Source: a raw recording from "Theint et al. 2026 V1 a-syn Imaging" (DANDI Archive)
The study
Lewy body dementias involve alpha-synuclein aggregates in cortical neurons and impaired visual perception. The authors inject primary visual cortex (V1) of Thy1-jRGECO1a mice with alpha-synuclein pre-formed fibrils, which seed aggregates, or a control solution, and image awake mice through a cranial window over the following months.

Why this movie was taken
It is one of many recordings of spontaneous or grating-evoked activity, not chosen for what it shows. Here an awake, head-fixed mouse faces a black screen, 4 months after injection; which injection it got is not stated. Two-photon imaging of upper-layer V1 shows the red calcium indicator jRGECO1a, brighter when neurons and their processes fire; it does not report aggregates. Left: fluorescence. Right: rise above each pixel's 30th percentile in this clip (dF/F, black 0%, white +66%), same field; faint flickering grain is photon noise. Pixels 1.1 µm, no scale bar. Raw imaging 10 Hz, 4 frames averaged, so 0.4 s per frame, 150 frames, 0 to 59.6 s, an excerpt from late in a 3000-frame recording. Frames are rigidly aligned; motion in depth remains; bleaching is uncorrected. No stimulus is recorded.

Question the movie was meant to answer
What spontaneous activity do neurons in this V1 field show without patterned visual stimulation, in which cells, when, and how coordinated?

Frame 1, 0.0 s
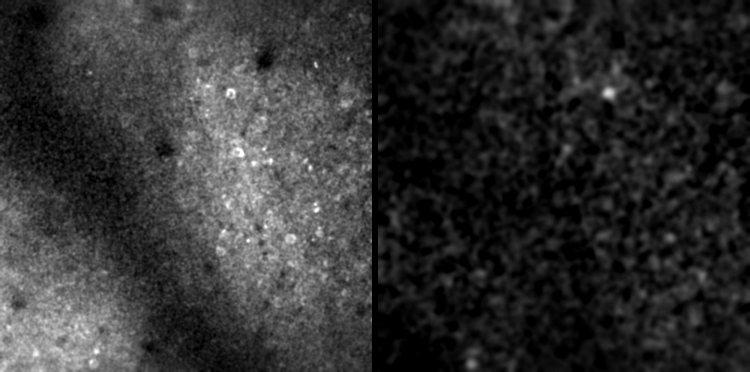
The field is a patch of upper-layer V1 in an awake mouse, where Thy1-driven jRGECO1a labels mainly excitatory pyramidal neurons. Several cell bodies appear as small rings because the indicator fills the cytoplasm and is largely kept out of the nucleus. The hazy, grainy glow between them is neuropil, a mesh of dendrites and axons too fine to resolve. A broad dark diagonal band splits the tissue, probably the shadow of a large surface vessel absorbing light; the small dark holes are probably vessels in cross-section.

When a neuron fires, voltage-gated channels admit calcium, which binds jRGECO1a and brightens it. In V1 neurons of lightly anaesthetised Thy1-jRGECO1a mice the signal halves in about 0.11-0.18 s (PMC6181368), so a single burst should fade within a frame or two here. With only a black screen in view, activity should come from recurrent cortical circuits, thalamic input and behavioural state. The clip asks which cells fire, and whether together.

At this moment the network is mostly quiet. One ring-shaped soma in the upper part of the brighter tissue stands well above its baseline, so it has probably just fired. A soma across the vessel shadow, near the lower edge, is weakly raised, and another ring-shaped cell is fainter still. The neuropil shows no clear collective rise. Some compact bright puncta show little dF/F, so they may be indicator held in lysosomes, where jRGECO1a accumulates and stops responding (PMC4846379).

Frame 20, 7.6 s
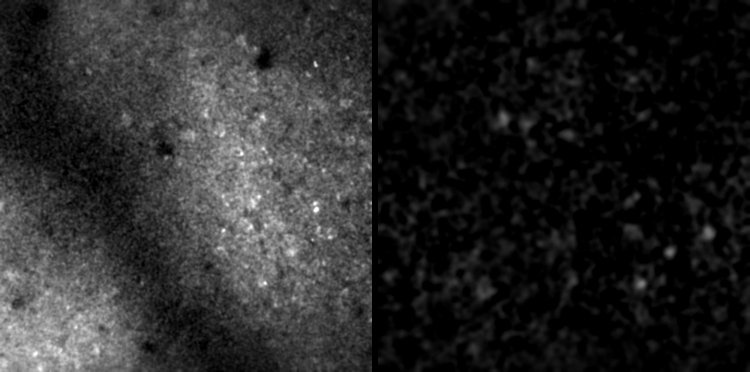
The neurons fire sparsely and mostly in turn, with no field-wide burst. The upper soma raised at 0.0 s holds its signal to 0.4 s, so it probably kept spiking, and is back at baseline by 1.2 s. By then, a short row of signal lower in the brighter tissue has appeared, either a dendrite filling with calcium or adjacent active cells. At 2.4 s, a ring-shaped cell that was only faint at the start becomes the brightest for a single frame, as a brief burst should look with this fast indicator, while a soma across the vessel shadow also rises.

From 3.2 to 4.0 s another cell across the shadow stays strong for three frames, and one in the central tissue lasts to 4.4 s. Both outlast the indicator's decay, so they probably kept firing. Different somata follow at 5.2 s, and one lingers weakly to 6.4 s, when the neuropil brightens by 4-9% above its median across the field. Somatic rings, puncta and vessel profiles keep their places, so shared synaptic input or a change in arousal is likelier than a focus change. By 7.6 s, only a few weakly raised cells remain. Small, shifting groups like these are typical of awake upper-layer cortex and say nothing about which injection was given.

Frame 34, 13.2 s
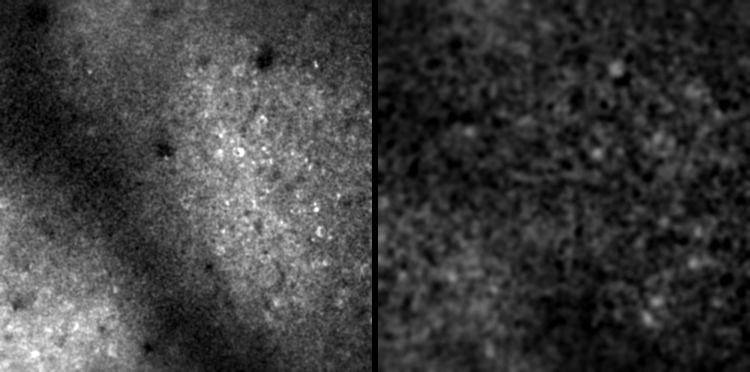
Small, changing sets of neurons keep firing, and the neuropil then passes through a deep lull and rebounds. After a quiet moment at 8.4 s, scattered somata on both sides of the vessel shadow rise at 9.6 s, one with a halo that may be its own dendrites or a neighbour. An upper soma leads at 10.0 s and is still raised at 10.4 s. A cell beside the upper vessel is weak then, peaks at 10.8 s and fades in steps through 11.6 s, as calcium does after a burst.

At 11.2 s, a bright soma-sized signal appears with a thin extension, probably a neuron and its dendrite. It coincides with one of the compact puncta I suggested might be inert, so that one at least belongs to, or overlies, an active cell.

From 12.0 to 12.8 s hardly any soma is raised and the neuropil sits about a tenth below its median. At 13.2 s it jumps to 5-11% above, with only a few modest somata. Rings, puncta and vessel profiles look alike in the lull and the rebound, so axons and dendrites probably paused and resumed activity together. Other work finds V1 neuropil coherent over at least 200 µm (PMC5519560).

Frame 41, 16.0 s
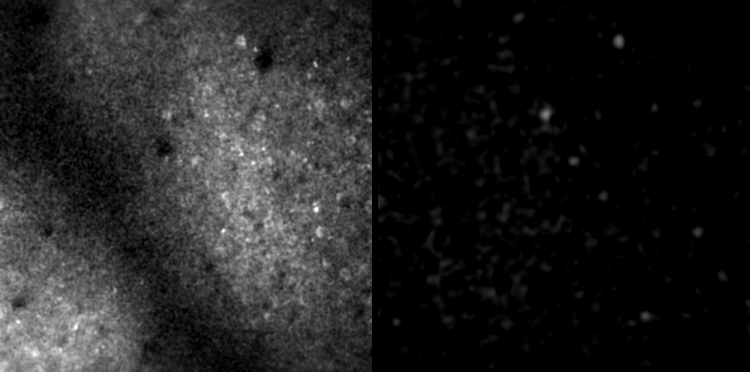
The neurons continue to fire in turn over raised neuropil, and then the whole field falls quiet. At 13.6 s two somata across the vessel shadow rise strongly. The lower one peaks again at 14.4 s and fades only by 15.2 s, far longer than one burst would last with this indicator, so it probably spiked repeatedly; its partner is back near baseline by 14.0 s. Three spots then form an oblique row about 45 µm long in the brighter tissue, again either a dendrite or neighbouring cells.

A soma near the upper vessel is strong at 14.8 and 15.2 s. At 15.2 s another, lower in the brighter tissue, becomes the brightest of this interval for that single frame, which suits one brief burst. The soma just above the mid-field vessel outlasts both, to 16.0 s.

By then the neuropil has dropped from 4-9% above its median to 4-10% below it, and nearly every soma is at baseline. Rings, puncta and vessel profiles remain as sharp as before, so this is probably a brief lull in shared input rather than a view lost to motion.

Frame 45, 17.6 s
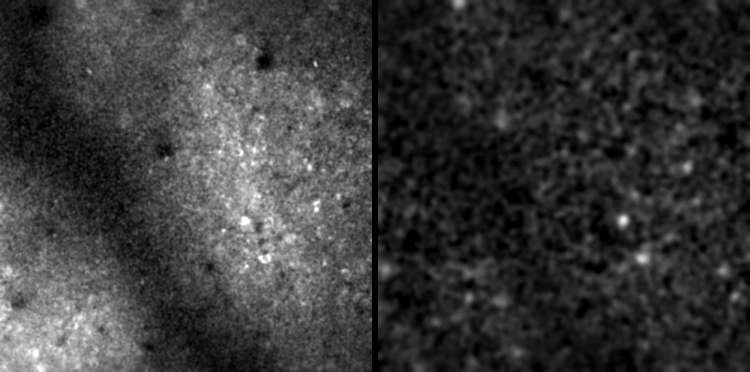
The neurons resume firing in small groups while the neuropil recovers from its lull at 16.0 s. At 16.8 s a soma at the upper edge of the field peaks, and another in the upper part of the brighter tissue brightens for that one frame; both are weak by 17.2 s. A soma across the vessel shadow, which began to rise at 16.8 s, is then the strongest and has faded by 17.6 s. Such one-frame signals are what brief bursts should look like with an indicator that halves in under 0.2 s.

Two cells about 50 µm apart in the lower brighter tissue now lead. The ringed one climbs over two frames, which suits calcium building up over several spikes, whereas the other appears abruptly.

By 17.6 s the neuropil is 5-7% above its median in every region, including the shadow, where light scattered from other depths probably contributes. Shared input probably drives this recovery, and it draws in only a few somata strongly.

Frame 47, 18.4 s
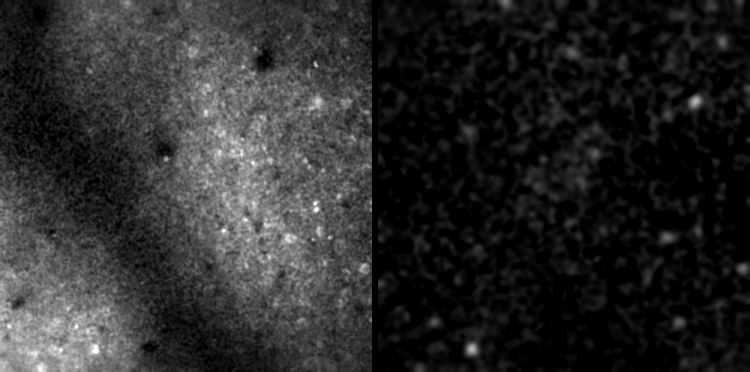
The network's active set turns over again as the shared neuropil signal subsides. The two cells that led at 17.6 s are both near baseline by 18.0 s, the ringed one only slightly raised. Loss within 0.4 s is ordinary for this indicator, so their firing had probably stopped.

By 18.4 s the neuropil has dropped from 5-7% above its median to roughly that median, most completely outside a faint patch in the central brighter tissue. This is a return to the usual level, not a collapse, and the rings, puncta and vessel profiles are unchanged.

Two distant somata now stand out: one in the upper brighter tissue, faintly raised at 17.6 s, and one across the shadow that was at baseline at 18.0 s. Rising while the neuropil falls, both probably spiked. With only two cells in a single frame, their shared timing is weak evidence of coordination.

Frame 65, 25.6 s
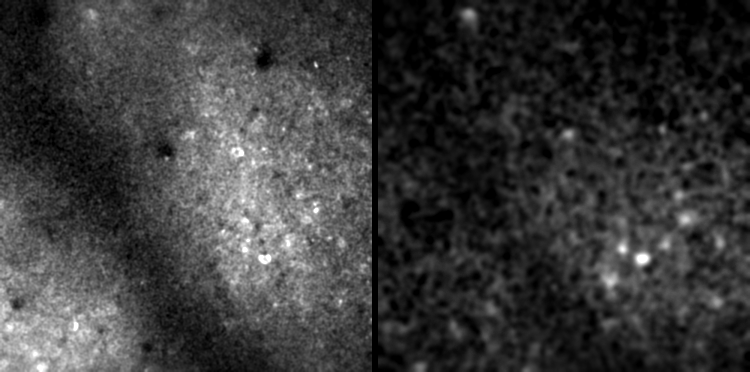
The network ends this interval with a tight local cluster, after several seconds of cells firing in scattered groups. The soma across the vessel shadow seen at 18.4 s has mostly faded by 18.8 s, then rises again at 19.6 and 20.4 s, so it probably fires in separate bursts. Another group follows at 20.8 s, led by a cell beside the upper vessel with two in the central tissue. The upper soma of 18.4 s returns at 21.6 s and is still raised at 22.0 s, then again weakly at 24.4 s. A ringed soma toward the field's edge dominates at 22.8 and 23.2 s and is weaker by 23.6 s, which suggests sustained spiking followed by calcium clearance.

At 25.6 s a bright ringed soma and several neighbours rise together in the lower brighter tissue. The neuropil there reaches 14% above its median while it is barely changed near the upper vessel. A rise this local suggests shared synaptic input to one patch, although the neuropil signal may also include the active cells' own dendrites. A sharp central ring shows little dF/F, so not every nearby cell is drawn in.

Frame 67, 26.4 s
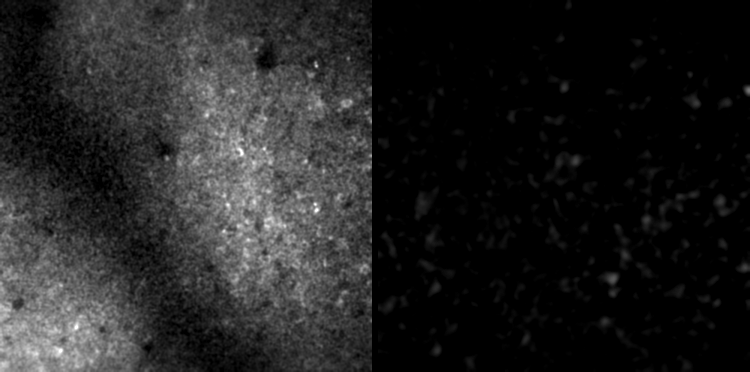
The neurons hand activity on within the lower brighter tissue, and then somata and neuropil fall quiet together. By 26.0 s the ringed soma that led the cluster is at baseline, a loss this fast indicator allows once spiking stops. A neighbour only moderately raised at 25.6 s instead peaks, consistent with added spikes, and a compact soma-sized signal appears at the edge of the field, with a weaker pair nearby. The neuropil in this patch is still about 11% above its median, so local input probably persists and recruits cells in sequence rather than all at once.

At 26.4 s the neuropil drops to 6-8% below its median on both sides of the vessel shadow. The late-peaking neighbour keeps a little over a third of its peak signal, an ordinary calcium decay over 0.4 s. Somatic rings, puncta and vessel profiles stay in place, so a brief pause in shared input is the likelier reading than tissue motion.

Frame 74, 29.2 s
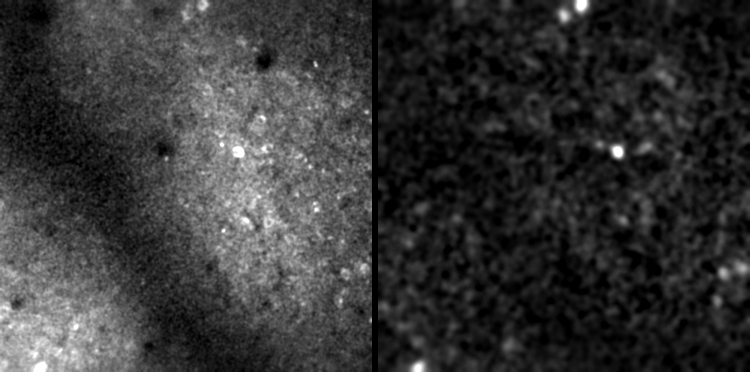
Individual neurons fire through a deep lull in the neuropil, and several more join as it recovers. The central ringed soma begins to rise at 26.8 s, peaks at 27.2 s and decays through 27.6 s to baseline by 28.0 s, all while the neuropil is below its median. That is a clear single transient, so it probably spiked. Its nucleus-free ring and centre brighten together; it looks filled mainly because the display saturates. Another soma toward the field's edge flashes for one frame at 27.6 s.

At 28.0 s the neuropil is 10-14% below its median and almost no cell is raised. A soma at the field's edge rises at 28.4 s against this low background, peaks at 28.8 s and is weaker by 29.2 s, as calcium would after a brief burst.

The neuropil climbs back to 3-5% above its median by 29.2 s. The central soma then fires again, with two adjacent somata at the upper edge and one far across the vessel shadow. Their joint rise with the neuropil suggests shared input, though one frame cannot establish it.

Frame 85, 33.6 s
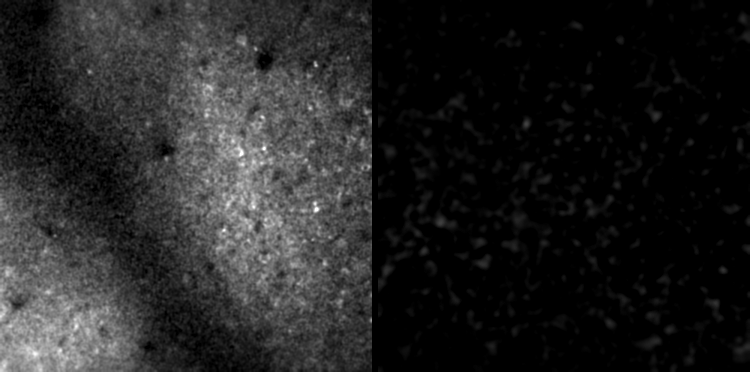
The neurons continue to take turns firing, one cell spikes repeatedly, and a larger group briefly fires together. By 30.0 s the central soma has little dF/F left; one upper-edge cell stays raised and a ringed soma lower in the brighter tissue joins. At 30.4 s two neighbours about 30 µm apart, low in the brighter tissue, rise within locally raised neuropil and are mostly cleared by 30.8 s.

A ringed soma toward the field's edge, weakly raised at 29.2 s, becomes strong at 31.2 s while the neuropil stays low. It remains raised through 32.8 s with a second peak at 32.0 s, then falls stepwise, so it probably fired a train of spikes before its calcium cleared.

At 32.4 s the lower ringed cell, the soma above the mid-field vessel, cells near the upper vessel and others across the shadow are active together, about 13 in all, with raised neuropil in the brighter tissue. Most have faded by 32.8 s. A different cell near the edge peaks at 33.2 s. By 33.6 s the neuropil is 4-7% below its median and nearly every soma is at baseline, while rings, puncta and vessels remain sharp, so the network has probably paused.

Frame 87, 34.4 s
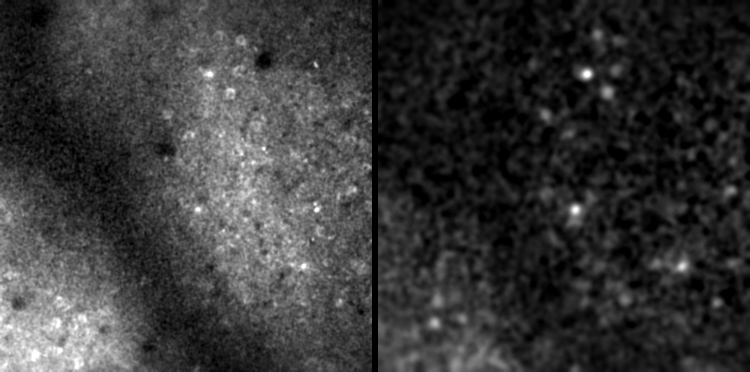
The neurons come back from a lull, with the strongest neuropil activity across the vessel shadow. At 34.0 s the neuropil is 8-12% below its median. Only two faint soma-sized signals stand out, one near the upper vessel and one low in the brighter tissue.

Just 0.4 s later three well-separated cells in the brighter tissue rise far above their surroundings, with weaker somata on both sides of the shadow. All were at or near baseline at 34.0 s, so they probably spiked in this interval and their onsets are nearly simultaneous.

The neuropil recovers unevenly. Across the shadow it reaches about 15% above its median, but only 3-5% in the brighter tissue. An overall change in brightness would not favour one side so strongly, so the axons and dendrites there probably received extra local input. Rings, puncta and vessel profiles look the same before and after, which argues against the tissue moving in depth.

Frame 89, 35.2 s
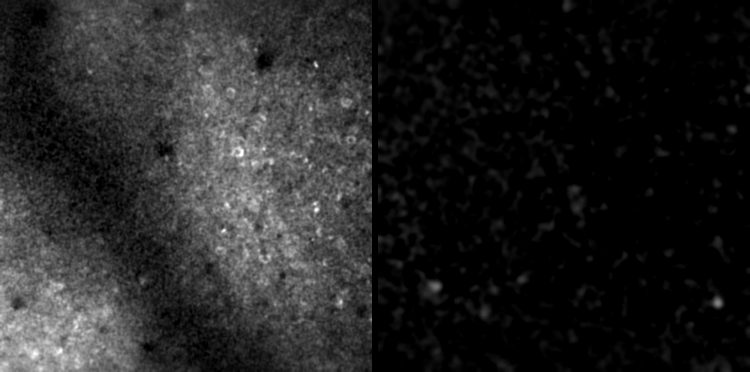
The neurons that rose together at 34.4 s do not keep firing as a group, and the field slips back into a lull within 0.8 s. The three leading cells separate first: by 34.8 s the lower one is weaker and the one toward the upper vessel has dimmed, while the central one stays strong and a lobe about 15 µm beneath it, either a neighbour or its own process, brightens. Staggered dimming of this kind fits calcium clearing after bursts that ended at different times.

By 35.2 s the neuropil is 6-8% below its median in the brighter tissue and about 3% below it across the shadow, where it had risen most. Only traces of the leading cells remain. The central ringed soma is crisp with almost no dF/F, so its brightness here is resting indicator rather than activity.

One soma near the field's edge, low in the brighter tissue, runs against the trend. It was faint at 34.4 s and strengthens slightly as its surroundings dim, so it probably kept spiking.

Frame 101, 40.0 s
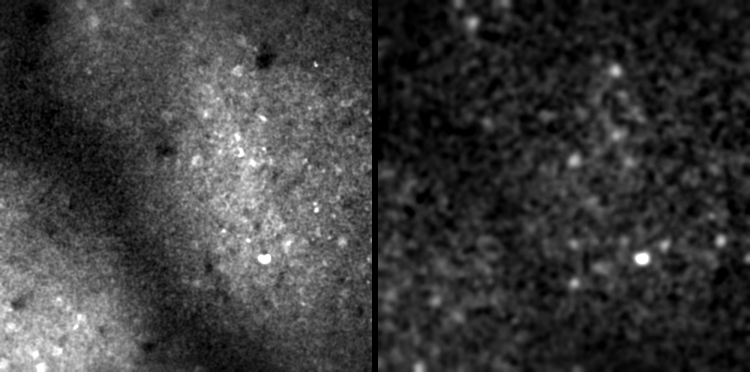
The neurons still fire in small, changing groups, and two cells give strong evidence of sustained spiking. At 36.0 s the neuropil returns to 3-5% above its median with several separated somata, including one beside the upper vessel. The soma that held its signal at 35.2 s is no longer raised, but one nearby at the field's edge takes over: it is strong from 36.4 to 37.2 s and the brightest cell at 36.8 s, while the neuropil falls below its median. Three strong frames mean that it probably kept firing, and its loss by 37.6 s is ordinary clearance.

At 38.4 s the central ringed soma and two others rise weakly against quiet neuropil. A lower ringed cell begins to rise at 38.8 s and climbs in every frame to 40.0 s, from about 16 to 26, 46 and 58% of its resting brightness above its surroundings. It keeps climbing at 39.6 s, when the neuropil dips, so calcium is probably accumulating over repeated spikes. By 40.0 s the neuropil is 5-9% above its median and about ten cells are active.

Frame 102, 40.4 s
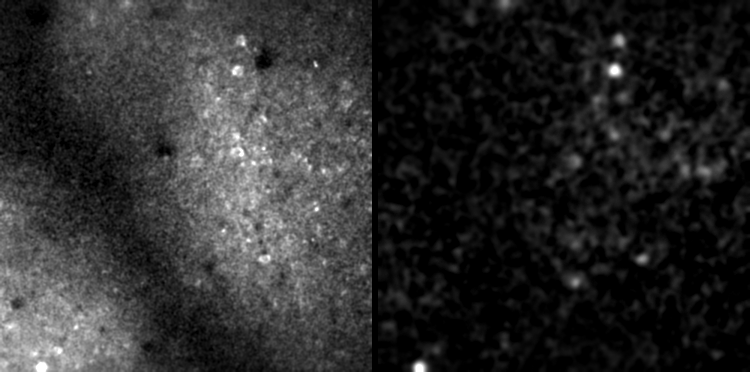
The neurons pass the lead to other cells within 0.4 s. The lower ringed cell keeps about 60% of its signal, slower than one burst usually clears, so it may have added a few spikes as its train ended. It shows as an open ring again because it no longer saturates the display.

As the neuropil falls from 5-9% above its median to near or below it, the soma beside the upper vessel and a distant one at the lower edge across the shadow, both modestly raised before, become the strongest. Rising against that trend, both probably fired more spikes.

A second ringed soma about 35 µm beyond the vessel-side cell appears in the same frame. The two neighbours may share local input, but one coincidence is weak evidence. The central soma stays a crisp ring with little dF/F, so it is at rest while cells around it fire.

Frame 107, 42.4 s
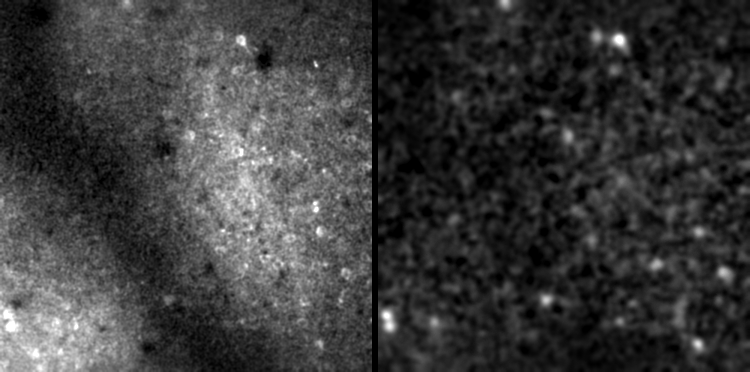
Two neighbouring neurons near the mid-field vessel fire through a lull, and then many cells become active together. Most leading cells of 40.4 s have faded by 40.8 s, and weak somata appear low in the brighter tissue and across the shadow. At 41.2 s the neuropil is 7-14% below its median and no soma stands out.

The two neighbours, about 35 µm apart, rise at 41.6 s against this dark background. One strengthens at 42.0 s while its partner fades, then weakens at 42.4 s even as the neuropil brightens, which suits a short burst followed by calcium clearance.

At 42.4 s the neuropil jumps to 6-9% above its median and about 17 cells on both sides of the shadow are raised in the same frame, more than chance alignment of separately timed cells would usually give. The upper vessel-side soma leads, with a thin process that is probably a dendrite, and a close pair at the border across the shadow is nearly as strong. Rings, puncta and vessel profiles stay in place, so shared input or arousal probably drives this modest population event.

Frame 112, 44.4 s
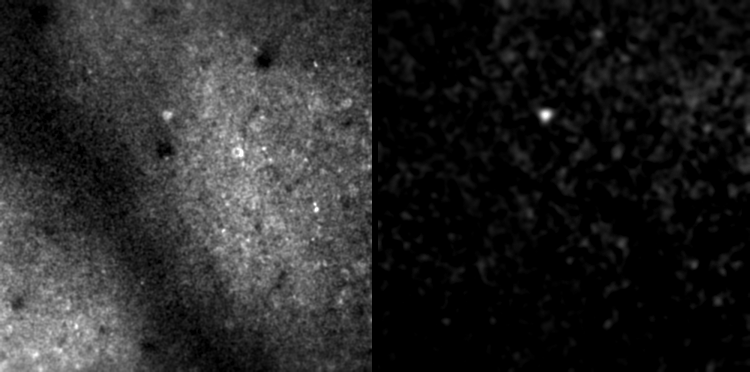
One neuron toward the field's edge, low in the brighter tissue, gives unusually clear evidence of a burst, while the rest of the population keeps changing membership. Moderately raised at 42.4 s, it becomes by far the brightest cell at 42.8 s as the neuropil dims, falls steeply by 43.2 s, is weaker still at 43.6 s and reaches baseline at 44.0 s. That graded fall, continuing even as the neuropil recovers at 43.6 s, fits calcium clearance with perhaps a few late spikes.

The upper vessel-side soma loses most of its signal by 42.8 s and the rest by 43.2 s, the ordinary decay of a single burst. One low soma in the brighter tissue and one across the shadow are raised at 43.2 s, and another in the central tissue at 43.6 s, each briefly.

By 44.4 s the neuropil is 6-7% below its median in the lower field and across the shadow but unchanged near the upper vessel, so the lull is regional. A soma just above the mid-field vessel appears abruptly and nearly alone, from baseline at 44.0 s, so it probably fired.

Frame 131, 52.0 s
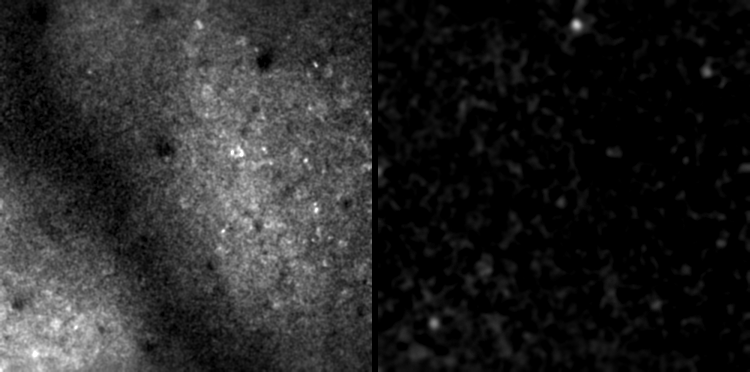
The neurons keep firing in small groups, broken by one broad joint event and one local cluster. At 46.4 and 46.8 s scattered somata rise together, about 16 by 46.8 s, while the neuropil stays within 3% of its median. Independently timed cells would seldom align so widely, so shared input probably recruits them. By 47.2 s most have dropped out. The upper vessel-side soma also fades, then fires again with its process at 48.0 s.

After a quiet view at 49.6 s, a ringed soma toward the field's edge and two neighbours low in the brighter tissue become active at 50.0 to 50.4 s. Two more ringed somata about 40 µm apart begin at 50.4 s and peak together at 50.8 s, while the neuropil falls, and both are gone by 51.2 s. Cells this close with matching onset and decay may share local input. The vessel-side soma is raised again at 50.8 s, as is the cell above the mid-field vessel last seen at 44.4 s.

By 52.0 s these cells are quiet and the neuropil of the brighter tissue is 5-7% below its median. A soma near the upper edge now leads, with a weaker one across the shadow.

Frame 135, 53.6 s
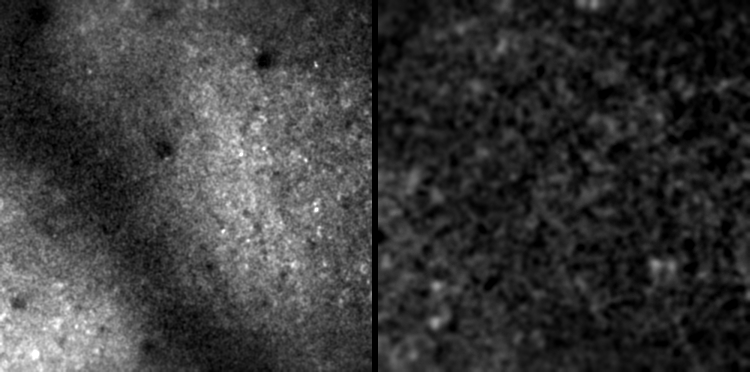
One neuron across the vessel shadow gives good evidence of a short burst while the rest of the active set keeps changing. It is barely raised at 52.4 s, becomes the brightest cell at 52.8 s, then fades in steps through 53.2 s to a weak remnant at 53.6 s. It dims while the surrounding neuropil stays 8-9% above its median, so its own calcium is probably clearing. It is a different cell from the one seen there at 52.0 s, which disappears and is weakly raised again at 53.6 s.

The upper-edge leader fades, rising slightly again at 52.8 s, and a close pair at the field border is weakly active at 53.2 s. Two somata beside the paired puncta appear at 52.8 s, and the stronger one is down to less than half by 53.2 s, the decay expected after a brief burst.

The neuropil rise begins across the shadow at 52.8 s, when the upper brighter tissue is still below its median, and reaches 3-10% above by 53.6 s everywhere. A wave of shared input recruiting one side first could do this. Two weak neighbours less than 20 µm apart, low in the brighter tissue, may be firing together.

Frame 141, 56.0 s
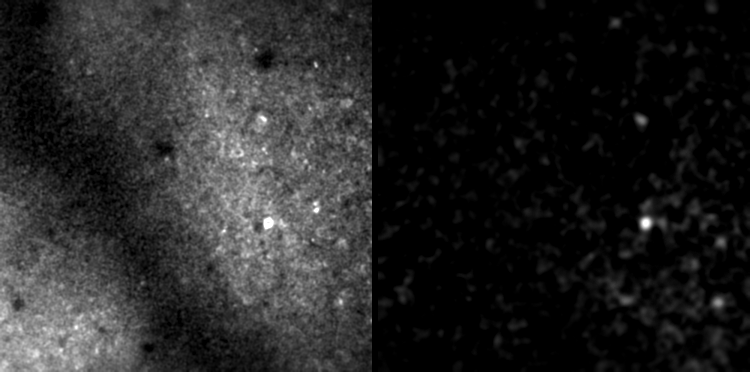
The neurons hand activity from group to group, and one cell near the field's edge gives good evidence of spiking. Weakly raised at 54.4 s, it strengthens in every frame and leads at 55.6 s although the neuropil falls from about 7% above its median to slightly below it, which suits calcium building over several spikes. Its steep fall by 56.0 s is ordinary clearance. A soma about 55 µm away, strong at 54.8 and 55.2 s, is only faint by 55.6 s, so it probably stopped firing earlier.

Several somata across the shadow rise together at 54.4 s and mostly drop out by 54.8 s even though the neuropil there stays high. They may have fired one brief joint volley. The low pair from 53.6 s is down to one weak cell by 54.0 s. At 54.8 s the active set shifts to the brighter tissue, where several separated somata are raised with the neuropil.

At 56.0 s a different soma in the central brighter tissue stands out abruptly while the neuropil is 1-6% below its median, so it probably fired a short burst.

